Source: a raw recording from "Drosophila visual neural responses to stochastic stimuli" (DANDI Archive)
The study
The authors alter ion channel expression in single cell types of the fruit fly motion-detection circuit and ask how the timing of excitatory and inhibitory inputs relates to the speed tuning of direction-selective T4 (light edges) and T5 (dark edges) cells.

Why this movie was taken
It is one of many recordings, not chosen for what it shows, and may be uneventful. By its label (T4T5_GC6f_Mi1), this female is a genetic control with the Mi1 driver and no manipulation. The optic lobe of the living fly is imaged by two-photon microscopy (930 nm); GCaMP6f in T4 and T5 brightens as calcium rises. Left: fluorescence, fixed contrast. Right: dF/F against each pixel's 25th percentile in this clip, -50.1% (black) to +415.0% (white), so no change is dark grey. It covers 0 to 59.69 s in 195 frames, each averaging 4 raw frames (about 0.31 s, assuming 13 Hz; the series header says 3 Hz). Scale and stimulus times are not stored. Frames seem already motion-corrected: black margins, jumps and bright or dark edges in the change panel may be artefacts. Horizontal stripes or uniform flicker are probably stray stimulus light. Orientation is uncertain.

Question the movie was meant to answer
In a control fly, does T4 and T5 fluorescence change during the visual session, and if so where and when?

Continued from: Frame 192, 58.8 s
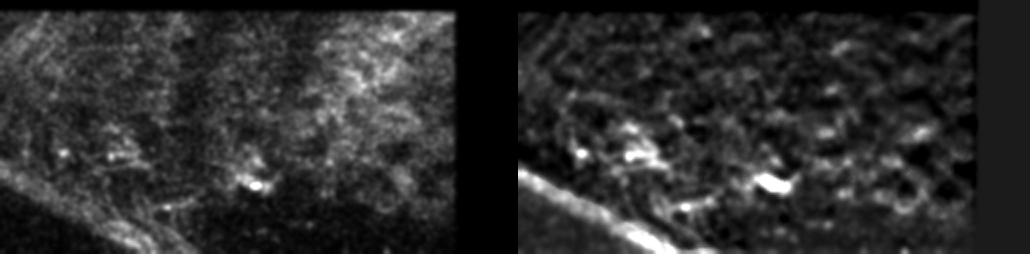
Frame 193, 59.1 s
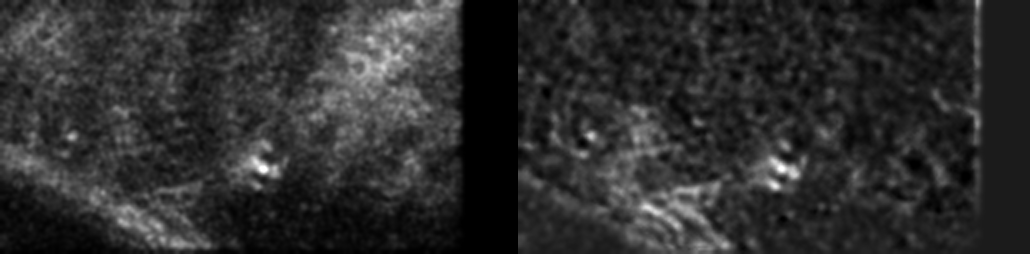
The fifth response is passing from one set of T4 or T5 terminals to others. The branched beads in the mid neuropil drop to a diffuse haze within 0.3 s, while the compact pair at the neuropil's edge becomes a tight group of several bright beads. The thin process beside the band remains active, and parallel fibres at the band's lower end now stand out next to it, probably neurites of neighbouring columns carrying excitation. This fork-like arrangement together with the edge beads resembles the first response's onset more closely than before, so similar cells may be responding to a repeated stimulus.

The brain also shifts clearly, carrying the edge beads and the band-side punctum together. The band's bright rim disappears with that shift, so part of the band signal at 58.8 s was displacement. The punctum dims too, so a depth change probably exaggerates the mid-neuropil drop. Stripes among the fibres may partly reflect displacement, but the edge beads stay bright after moving with the tissue, which favours real calcium.

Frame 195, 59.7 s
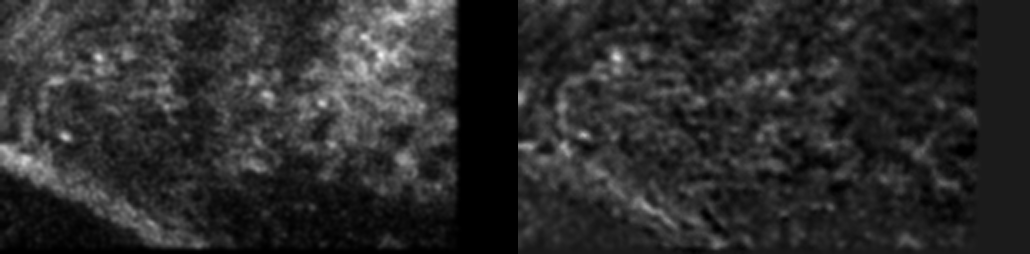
The first cells of the fifth response lose their calcium signal as the clip ends, and deeper ones probably take over. The cluster of terminals at the neuropil's edge shrinks to one elongated bright bead by 59.4 s and a faint patch by 59.7 s, while the forked process and fibres at the band's lower end weaken. Excitation has probably ended there, leaving calcium clearance and GCaMP6f unbinding to lower the signal. The neuropil also shifts and sharpens, so a depth change may exaggerate the drop.

By 59.7 s a spot deeper in the neuropil beyond the punctum, weaker spots toward the brightest zone and a curved process beside the punctum rise modestly. The curved process follows almost the same course as one active at 11.7-12.0 s, after the fork and edge pair had faded in the first response. The same order of structures makes recruitment of the next cells likelier than a change of plane, though the plane has changed too. Activity is again moving away from the dim region.

Stray light is still rising, so a light edge is probably still crossing the screen. Its direction in the fly's view remains unknown.

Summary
T4 and T5 compare excitation and inhibition from neighbouring points of the eye, so light or dark edges moving in the preferred direction raise their calcium most. In this control fly the cells were near rest at first, then responded in five episodes starting at about 10, 23, 34, 46.5 and 58 s. The first four lasted about two to four seconds; the clip ends during the fifth. Stray stimulus light, visible even beyond the tissue, rose with the first, third and fifth episodes, fell with the second and fourth, and was nearly steady between them, so light and dark edges probably alternated. Calcium rose in small groups of beads, probably axon terminals, and in thin processes, probably their axons, then passed to neighbouring beads within a few tenths of a second. The third response had the brightest beads, more than five times baseline at 34.8 s; the first involved about as much tissue, and the fourth was weakest. Calcium clearance and GCaMP6f unbinding then probably returned the cells to rest. Brain movement caused many other changes.

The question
Yes, T4 and T5 fluorescence changes, locally and in time with the stimulus. Bead groups in the mid neuropil and nearer the oblique band respond at 10.2-13.2 s (12.6 s shown), 22.8-25.5 s, and 33.8-37.2 s (34.8 s shown), with a weaker mid-neuropil episode at 46.5-49 s (47.1 s shown) and another from about 58 s. The 0.0 s frame shows the resting state, and at 59.7 s the fifth response is passing to deeper cells. Three other control recordings show much the same light cycle and respond at similar times, though less clearly in the later episodes. Exact stimuli and their directions are not stored, layers are unidentified, and controls alone cannot show any effect of Mi1 manipulation.

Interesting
1. Beads are recruited in sequence, away from the dim region in responses one, two and five, toward it in three and four. Edges probably crossed retinotopic terminals in opposite directions. The order is fairly certain, its cause moderately so. Mapping receptive fields with timed edges would test this.

2. The oblique band brightens only when the light rises; during the second and fourth responses it stays at baseline. It is probably the T4 dendrites in the medulla, which would make the darkening responses T5. Confidence is moderate. T4- and T5-specific drivers would test it.

3. The brightest neuropil lacks the severalfold rises seen elsewhere, but after the first response two rounded spots there rose by 60 to 75% and took about three seconds to fade. They could be cell bodies or large terminals; the rise is fairly certain, the identity unknown. A calcium-insensitive red marker and a nuclear label would help.

